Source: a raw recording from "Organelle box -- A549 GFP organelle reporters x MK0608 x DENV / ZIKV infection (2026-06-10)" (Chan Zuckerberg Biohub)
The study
Live human A549 lung adenocarcinoma cells carrying one GFP organelle marker and one mCherry virus reporter are filmed uninfected or infected with dengue or Zika virus, with the replication inhibitor MK-0608 or its solvent DMSO.

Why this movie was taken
It is one of 16 fields of the Zika-infected, DMSO (vehicle) condition; companion wells are uninfected and/or given 30 µM MK-0608. Fields of one well may overlap. Nobody chose it for what it shows. Top left: GFP-TOMM20 (mitochondrial outer membrane), a maximum projection that may miss part of the cells' depth. Top right: label-free phase, one plane. Bottom left: mCherry pAL17, a Zika translocation sensor; from general knowledge, not the record, such sensors are anchored in the endoplasmic reticulum and enter the nucleus when cut by viral protease. Bottom right: merge, GFP green, mCherry magenta. Spinning-disk confocal, 0.352 µm per pixel. Only 4 frames, at 0, 6, 12 and 18 h after the first; filming began a few hours after virus was added, exact delay and dose not given. Cells can move, divide or detach unseen between frames. Contrast is fixed, gamma 0.7; bright parts can saturate. Bleaching, drift and focus are uncorrected.

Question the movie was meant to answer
Do sensor location, mitochondrial appearance and cell shape change over 18 h in this well, and if so in which cells and when?

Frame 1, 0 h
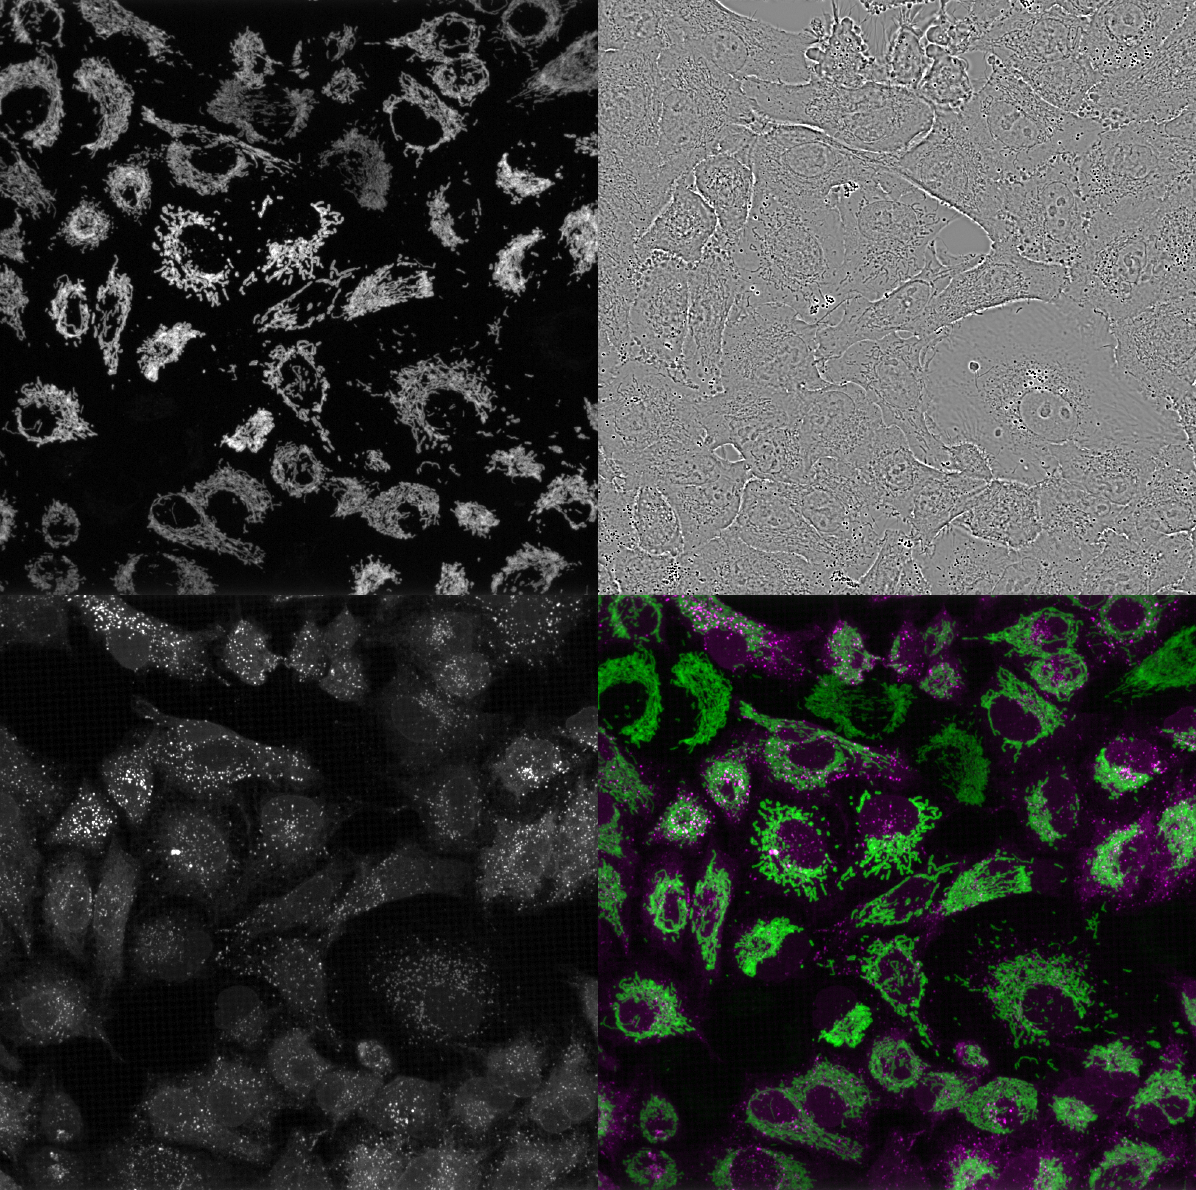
These A549 cells are flat epithelial cells whose mitochondria normally fuse, divide and travel along microtubules, supplying ATP and serving as a platform for innate antiviral signalling through MAVS. Zika virus replicates on remodelled endoplasmic reticulum, where its NS2B-NS3 protease cuts the viral polyprotein. If the sensor works as such reporters usually do, that protease should also release mCherry to enter the nucleus. With only vehicle present, replication is free to proceed, so the film asks which cells show this and whether their mitochondria and shape change with it.

At this first time point most cells are spread in a nearly continuous sheet, including one very large, thin cell, while a small cluster of cells is compact and rounded. TOMM20 outlines mostly tubular networks packed around or to one side of nuclei; two neighbouring central cells instead have thicker, shorter, more separate mitochondria. The sensor is diffuse with many cytoplasmic puncta, probably lysosomal or aggregated mCherry. Several nuclei carry a faint, even signal, but none stands out strongly. That could be early cleavage, leak of uncut sensor or out-of-focus cytoplasm, so infection cannot yet be assigned to any cell. Since virus was added hours earlier, this is not an uninfected baseline.

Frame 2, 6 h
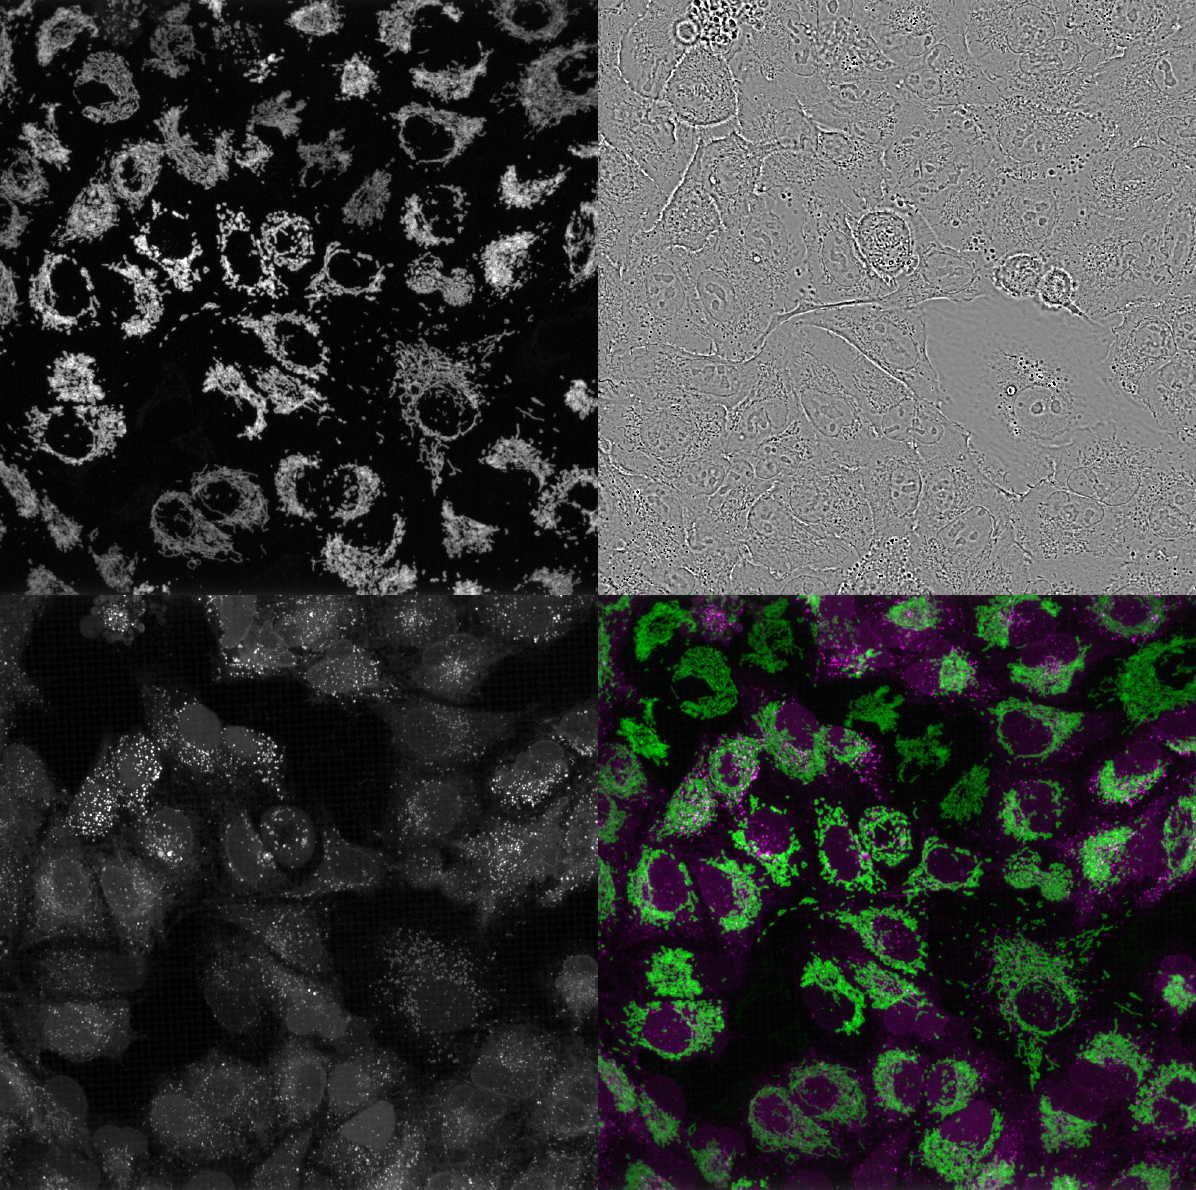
Zika protease activity is not yet convincingly visible in these cells. Many nuclei show as smooth ovals of mCherry, but they are no brighter than nuclei in an uninfected companion field at the same time: nuclear signal is about 1.3 times its surroundings here and 1.2 times there. Uncut sensor and overlying cytoplasm can therefore explain most of it. One nucleus among the sensor-punctate cells and one at the lower edge stand out slightly and may be early responders. In dengue-infected cells a similar ER-anchored reporter began to enter nuclei about 8 h after infection (PMC9640912), so a lag is expected. The very large cell keeps a punctate sensor and a weakly marked nucleus.

Mitochondria are already shortening, suggesting more fission or less fusion. Connected TOMM20 pieces are smaller than at 0 h across the field, most clearly in the central cells, whereas the large cell and a lower adjoining pair remain tubular. Uninfected fields show no comparable loss, so infection may contribute before the sensor reports it; the central cells, however, had short mitochondria from the start.

One central cell has rounded up, probably for mitosis, and two small round neighbours beside the large cell may be new daughters; a blebbing cell at the top is probably dying. The large cell withdraws one margin as neighbours advance, with little net change in its roughly 4,000 µm² spread.

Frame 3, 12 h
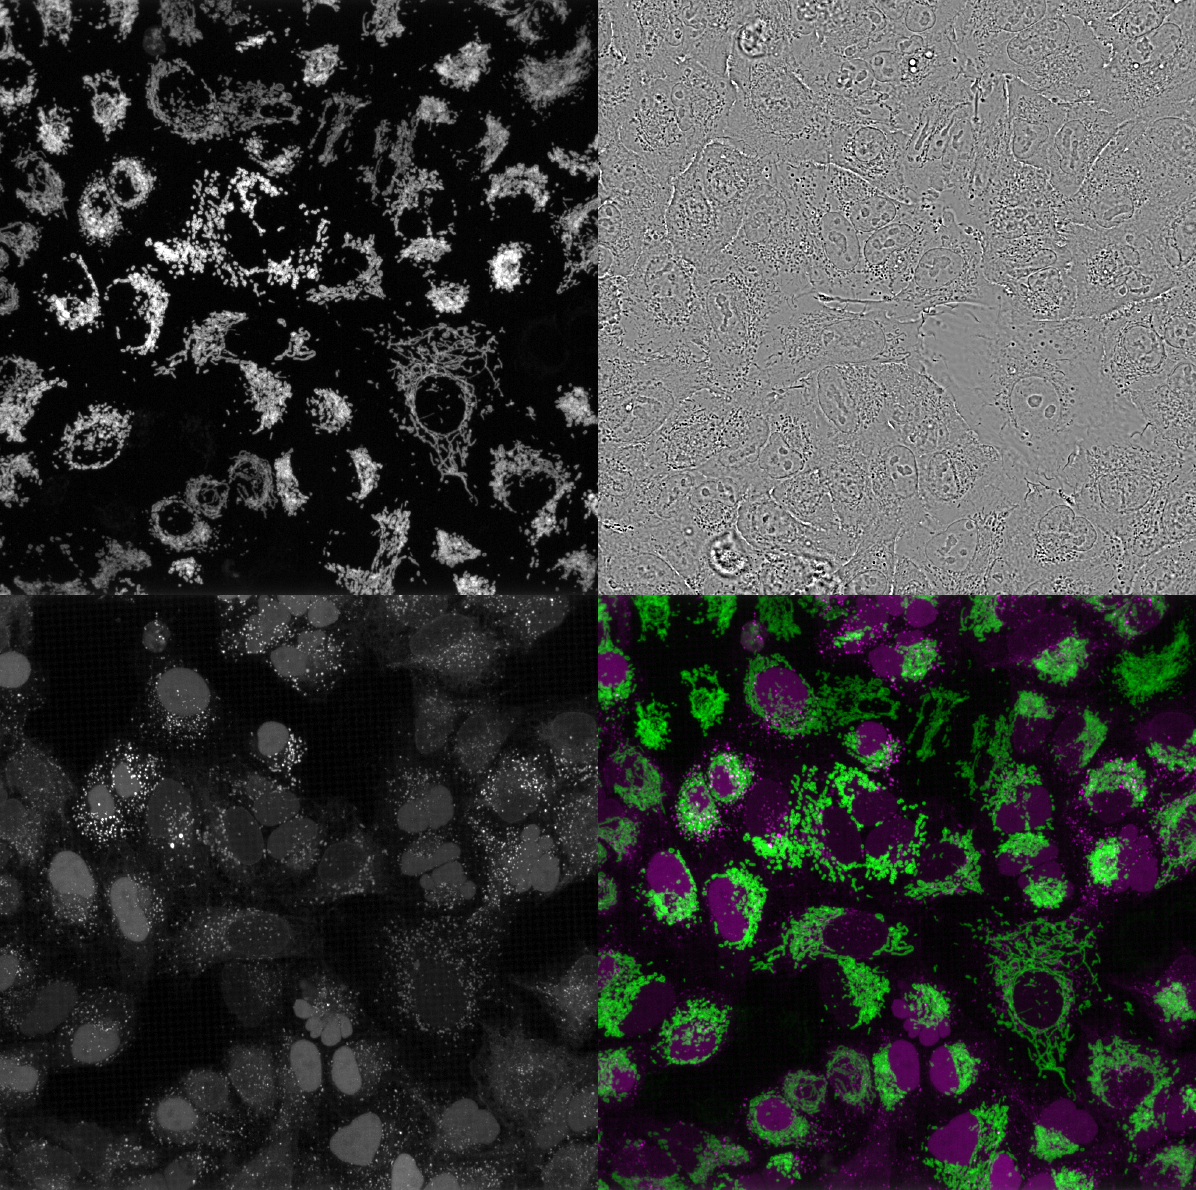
Cleaved mCherry now appears in the nuclei of many cells, the step expected when Zika protease cuts the sensor, and it does so unevenly through the sheet. In a hand-picked sample, 16 of 28 nuclei are at least twice as bright as their surroundings, against 1 of 25 at 6 h, and uninfected companion fields show no such rise. Two left-central cells, an upper cell and a lower pair are among the strongest, while the large cell still shows puncta and a weak nucleus. It may be uninfected, slower, or a poor sensor expresser.

Mitochondria have shortened further across the field, as they have in a second field of this well but not in uninfected ones, so infection probably contributes. Cell by cell, though, fragmentation does not follow the sensor. The central group has the roundest, most separate mitochondria but nuclei within the uninfected range, whereas the upper bright-nucleus cell retains a largely filamentous network and the large cell's tubules look longer. Fragmentation goes better with strong TOMM20 signal, so reporter dose could add to it.

Several marked nuclei are lobed, with mitochondria heaped beside them. Zika builds perinuclear replication factories from about 12 h in Vero cells (PMC5915449), which could press on nuclei; faulty mitosis is an alternative.

The rounded central cell has flattened, probably after dividing, since two small oval nuclei lie there; the round neighbours also appear to have respread, supporting daughters. New rounded, out-of-focus bodies near the lower edge may be detaching cells, but the sheet largely persists.

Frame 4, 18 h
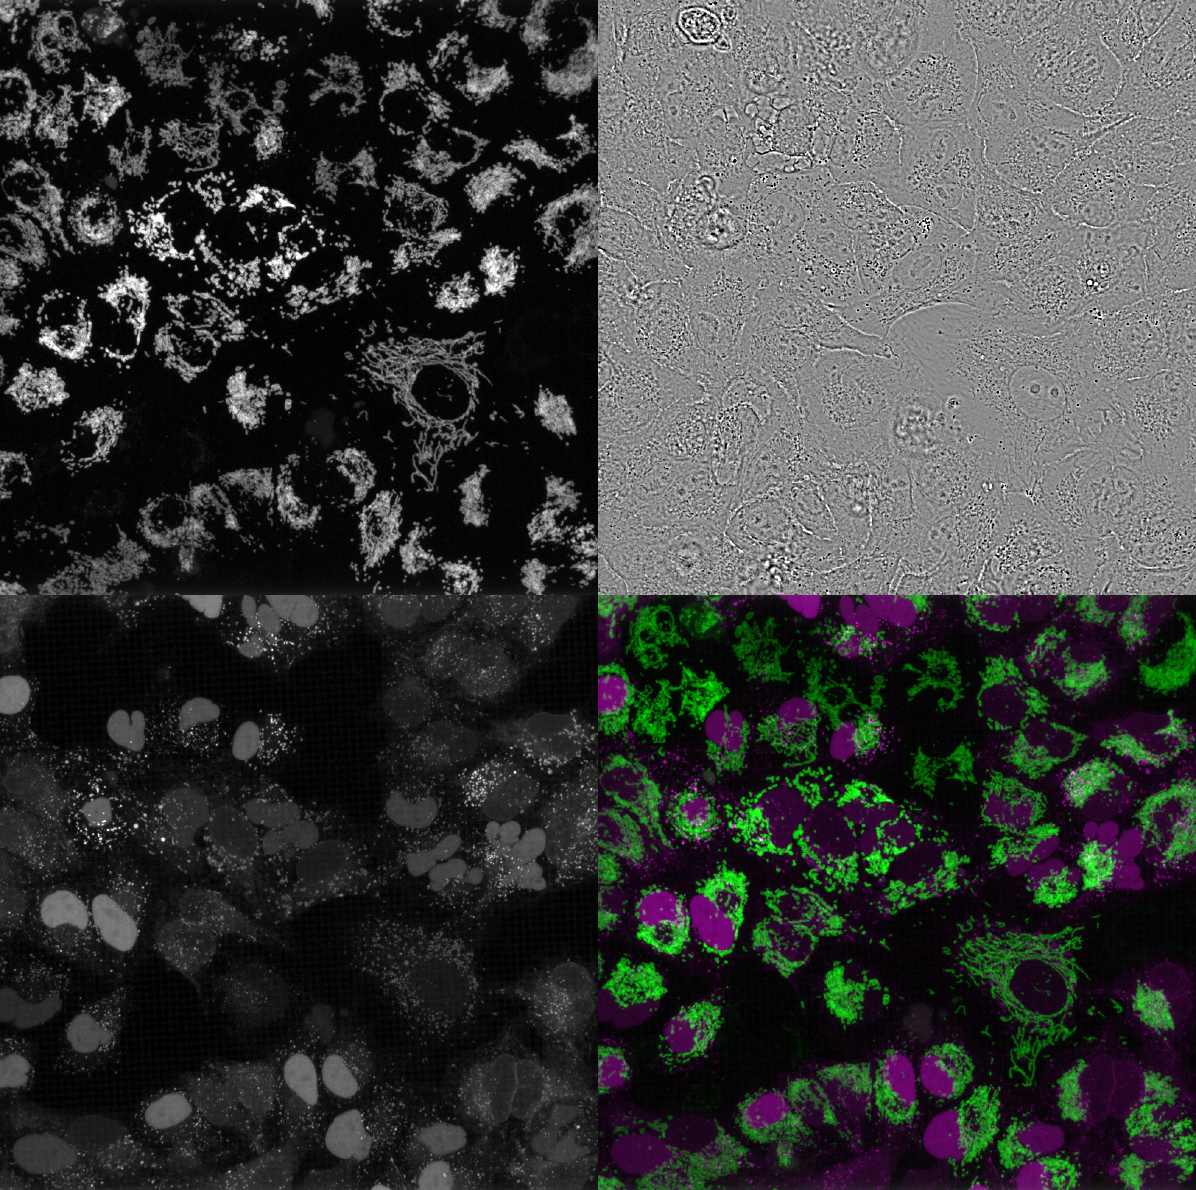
Cleaved mCherry is probably still building up, mainly in cells that were already responding, and some cells are now dying. The left-central pair has nuclei about half again as bright as at 12 h and the lower pair rises less, while the share of strongly nuclear cells hardly grows. The central group remains within the uninfected range, and the large cell still has puncta, a weak nucleus and even longer tubules. That stability argues against a field-wide imaging or culture effect, though it does not prove the large cell uninfected.

One left-central nucleus, oval at 12 h, is now kidney-shaped around heaped mitochondria, and the two central sister nuclei, also oval at 12 h, are now bean-shaped or lobed. Lobing that develops after division favours pressure from a perinuclear organelle mass, perhaps including viral replication membranes, over faulty mitosis in those cells.

The cell with the most lobed nucleus, beside the lower pair, has lost its nuclear mCherry and mitochondrial network; a granular, rounded body lies there, so it probably died and leaked. Of two sensor-punctate neighbours at upper left, one compact cell with a small, bright nucleus remains beside blebbing material. Near them, large clear blisters or vacuoles have appeared around a cell that keeps its nuclear mCherry and a filamentous network. Infection may be the cause, but reporter stress or abnormal division could also injure cells. Central mitochondria remain fragmented, still poorly matched to sensor strength.

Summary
In these A549 cells, the ER-anchored sensor probably reports Zika NS2B-NS3 protease by releasing mCherry into the nucleus, while TOMM20 shows mitochondrial networks that fusion and fission reshape. At 0 and 6 h the sensor was diffuse or punctate in the cytoplasm, and faint nuclei did not exceed those of uninfected cells. By 12 h more than half of the sampled nuclei were at least twice as bright as their surroundings, and by 18 h the same cells, notably the left-central and lower pairs, were brighter still. The very large cell kept puncta and a weak nucleus throughout.

Mitochondria shortened across the field from 6 h to 12 h and then held steady, so this began before the sensor clearly responded. A central group became most fragmented, several marked cells heaped mitochondria against indented nuclei, and the large cell's tubules lengthened. Cells still rounded and probably divided around 6 h. Between 12 and 18 h one cell with a lobed, marked nucleus apparently died, and another marked cell became surrounded by clear blisters or vacuoles. Most of the sheet survived, so sensor activation preceded widespread visible death.

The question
Largely answered for the sensor, partly for the rest. Sensor location changes between 6 and 12 h in many cells and intensifies by 18 h, strongest in the left-central, lower and several upper cells. No such change occurs in the three uninfected fields compared, and in an infected field given MK-0608 it is later and weaker, appearing mainly at 18 h. Infection is therefore the likely cause; viral protease remains inferred from the sensor's presumed design. Mitochondria fragment from 6 h here and in a second field of this well, but not in the uninfected or drug-treated fields. In other work Zika fragments mitochondria in neural cells and lowers mitofusin 2 (PMC7785723). Within this field, however, fragmentation does not follow nuclear mCherry; it follows TOMM20 brightness, and the central cells were unusual at 0 h. Shape changes include mitotic rounding at 6 h, lobed or indented nuclei at 12–18 h, and local death and blistering by 18 h; the large cell changes outline more than area. Six-hour gaps limit tracking and onset times, and fields of one well are not independent replicates.

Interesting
The two small round cells beside the large cell at 6 h lie where multilobed, mCherry-marked nuclei appear at 12 h and persist at 18 h. If they are daughters, faulty mitosis could explain their lobes; Zika causes extra centriolar foci and multipolar spindles in HeLa cells (PMC5303270). The central sister nuclei instead were oval at 12 h and lobed at 18 h, which favours indentation there. Both routes may operate, with moderate to low confidence; film chromatin every few minutes and stain lamin and viral envelope or double-stranded RNA.

The large cell combines persistent sensor puncta with lengthening tubules while the field around it fragments. It could be a polyploid or senescent cell that resists infection, or simply one that cleaves the sensor poorly. The contrast is clear, its cause uncertain; measure DNA content, senescence markers and viral RNA in the same cell.

Fragmented, strongly TOMM20-labelled mitochondria occupy two central cells at 0 h and a larger adjoining group later. Daughters may inherit this state, possibly through high GFP-TOMM20 expression rather than infection. The match between TOMM20 brightness and fragmentation supports this modestly; track lineages with a nuclear label and compare GFP dose, DRP1 activity and viral antigen.

